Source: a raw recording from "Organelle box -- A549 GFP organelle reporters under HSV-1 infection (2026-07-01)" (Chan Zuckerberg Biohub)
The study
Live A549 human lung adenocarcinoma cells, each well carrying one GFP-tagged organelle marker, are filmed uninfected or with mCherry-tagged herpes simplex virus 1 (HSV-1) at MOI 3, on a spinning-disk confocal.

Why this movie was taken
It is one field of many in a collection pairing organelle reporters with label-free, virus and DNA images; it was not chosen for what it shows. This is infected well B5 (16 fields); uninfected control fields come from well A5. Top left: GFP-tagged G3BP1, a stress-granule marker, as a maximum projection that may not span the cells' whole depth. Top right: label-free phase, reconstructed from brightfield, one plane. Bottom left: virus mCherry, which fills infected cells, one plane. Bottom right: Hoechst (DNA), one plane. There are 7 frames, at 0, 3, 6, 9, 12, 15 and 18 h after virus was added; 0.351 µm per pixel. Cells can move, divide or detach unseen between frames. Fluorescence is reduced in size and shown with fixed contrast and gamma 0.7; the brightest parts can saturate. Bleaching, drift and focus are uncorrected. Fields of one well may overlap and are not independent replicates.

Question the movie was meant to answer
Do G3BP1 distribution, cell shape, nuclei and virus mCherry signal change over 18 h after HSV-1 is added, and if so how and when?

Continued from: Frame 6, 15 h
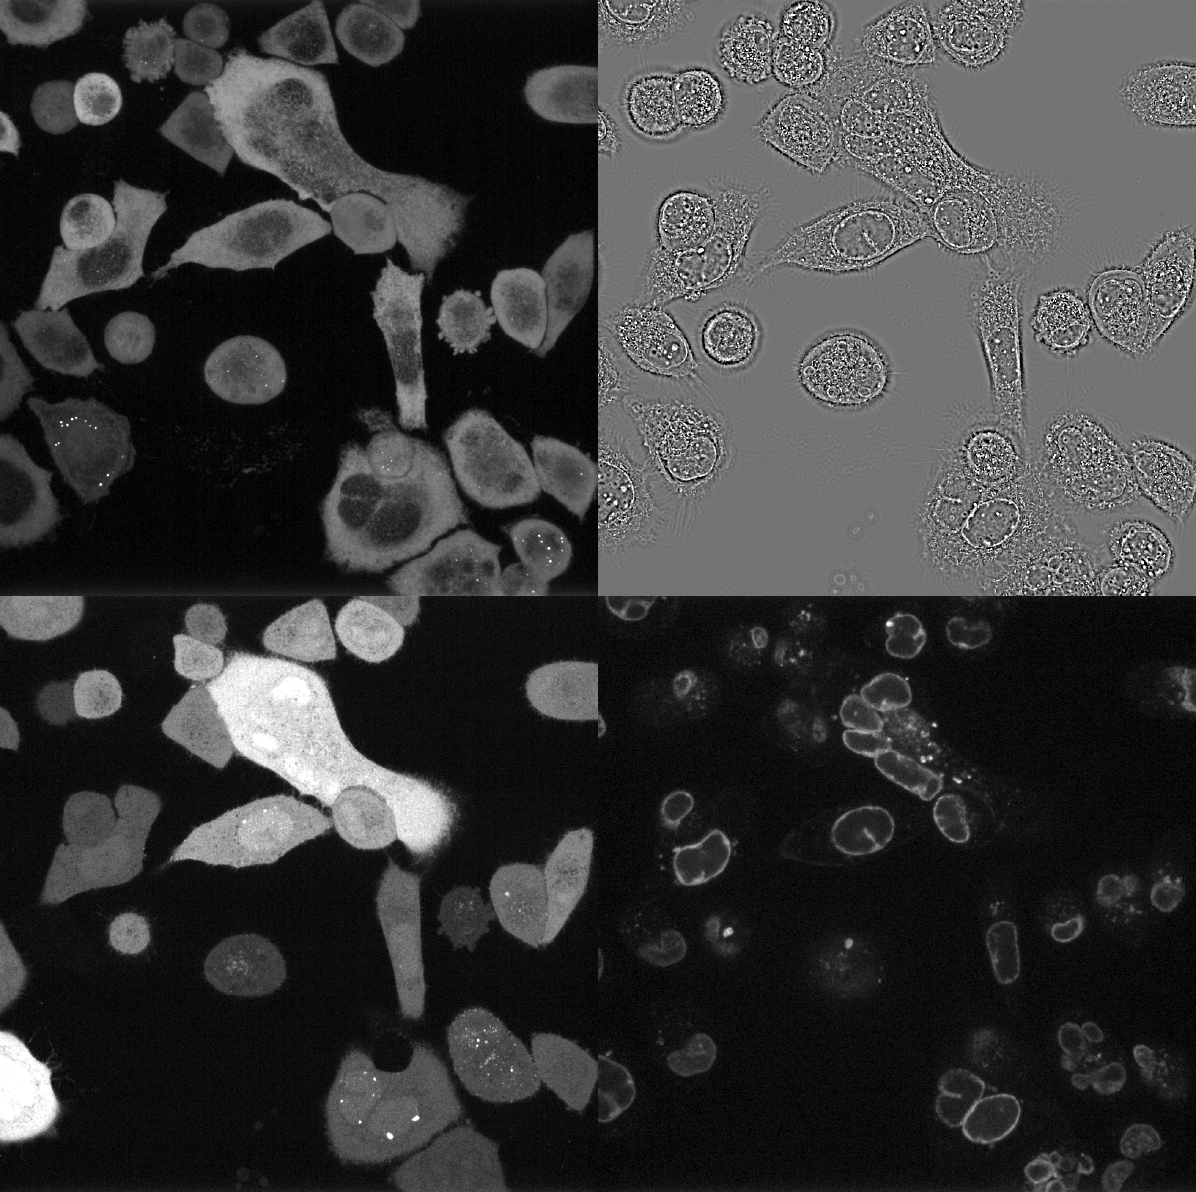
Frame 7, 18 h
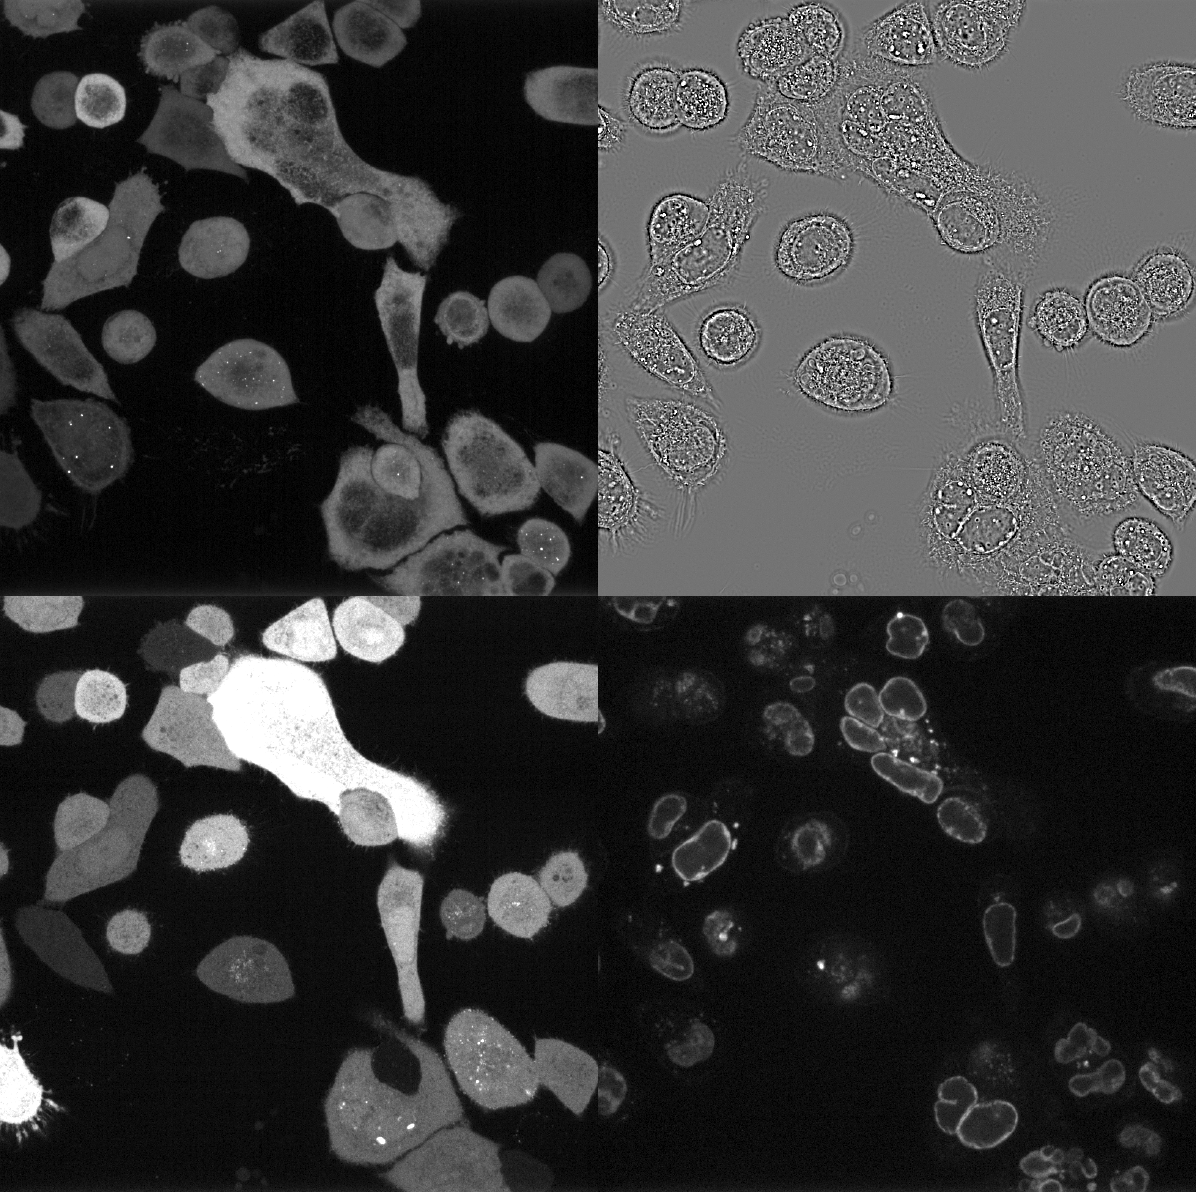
Infection is reaching its late stage: some cells round up, and in the lower-left, spindle and left-hand spread cells G3BP1 is no longer kept out of the nucleus. In the left-hand cell, which stays flat, the nuclear-to-cytoplasmic G3BP1 ratio jumps from about 0.25 to 1 since 15 h, so cell rounding alone cannot explain it. Failure of the nuclear barrier is a likely cause, since HSV-1 impairs pores and envelope late in other work [PMC6584977]; altered G3BP1 transport is possible. Hoechst still outlines that nucleus.

The spindle cell has rounded over a shrunken nucleus, the lower-left cell has contracted onto mCherry-positive retraction fibres, and a right-hand cell has rounded too; viral cytoskeletal disruption probably contributes.

The upper dotted cell at left and the re-spread knobbly cell at the top, barely positive at 15 h, are now clearly mCherry-positive with few bright foci. The central cell does the opposite: small foci have become more numerous while its mCherry stays strong, so viral expression does not simply abolish them. Two strongly dotted cells remain mCherry-dark.

Cytoplasmic G3BP1 has dimmed in many cells. Uninfected fields dimmed much less, so bleaching alone is unlikely; vhs-driven host shutoff may contribute, and in cells that lost exclusion, redistribution does too.

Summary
G3BP1 stays dispersed until stalled translation exposes mRNA on which it can condense. HSV-1 double-stranded RNA can cause that stall through PKR, while viral antagonists counter it [PMC6821131]. At 0 h the A549 cells were spread, with mostly diffuse G3BP1 and no visible virus mCherry. By 3 h some cells had retracted, two had apparently merged and three neighbours had gained G3BP1 foci. Foci brightened and spread to a minority of cells by 6–9 h, as mCherry appeared mainly in cells with smooth G3BP1, including a multinucleate body probably made by fusion. A second formed by 9 h. From 9 to 15 h mCherry rose and formed puncta, first in the spindle cell's nucleus, while Hoechst retreated to many nuclear rims, consistent with expanding replication compartments. Several dotted cells lost most foci, usually as mCherry became detectable. By 18 h some positive cells had rounded, and in at least three G3BP1 had lost its nuclear exclusion.

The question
Yes, all four features changed. In three uninfected fields the cells kept spreading and dividing, with no comparable dotted cells, field-wide retraction or widespread nuclear rims, so the changes go with the infected well, although one well cannot separate virus from well effects. G3BP1 formed foci in a minority of cells from 3 h, most clearly at 6–9 h; they later faded in several cells, persisted in two dark ones and returned in one positive cell. G3BP1 entered some nuclei by 18 h and dimmed more than in uninfected fields. Retraction began at 3 h and spread by 6 h, even to mCherry-dark cells, which may be infected below detection; some later re-spread. Nuclear rims sharpened in some cells at 6 h and were widespread by 15 h. Virus mCherry appeared at 6 h, was common by 9–12 h and brightest at 18 h. Three-hour gaps blur their order.

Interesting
1. Strong G3BP1 foci and strong viral expression rarely share a cell, and in several cells foci faded as mCherry first appeared. Translational arrest may delay infection until viral antagonists release it. The pattern is fairly clear but the cause is uncertain: one positive cell regained small foci and one cell lost foci while dark. Test with PKR knockout, G3BP1/2 knockout, puromycin labelling and faster imaging.

2. The upper multinucleate body shows mCherry early and becomes one of the brightest; part of it had apparently merged by 3 h, before any mCherry. Fusion may pool viral genomes, or heavily infected cells may fuse first. Fusion is probable; the direction is a guess. Test with membrane-labelled mixed cells, glycoprotein-null virus and mCherry normalised to nuclear number.

3. G3BP1 flooded the nuclei of three strongly infected cells between 15 and 18 h, one of them still flat, while Hoechst still outlined the flat cell's nucleus. The redistribution is clear; a leaking nuclear envelope is likely but unproven. Test with an inert nuclear-excluded fluorescent protein, a lamin marker and optical sections.

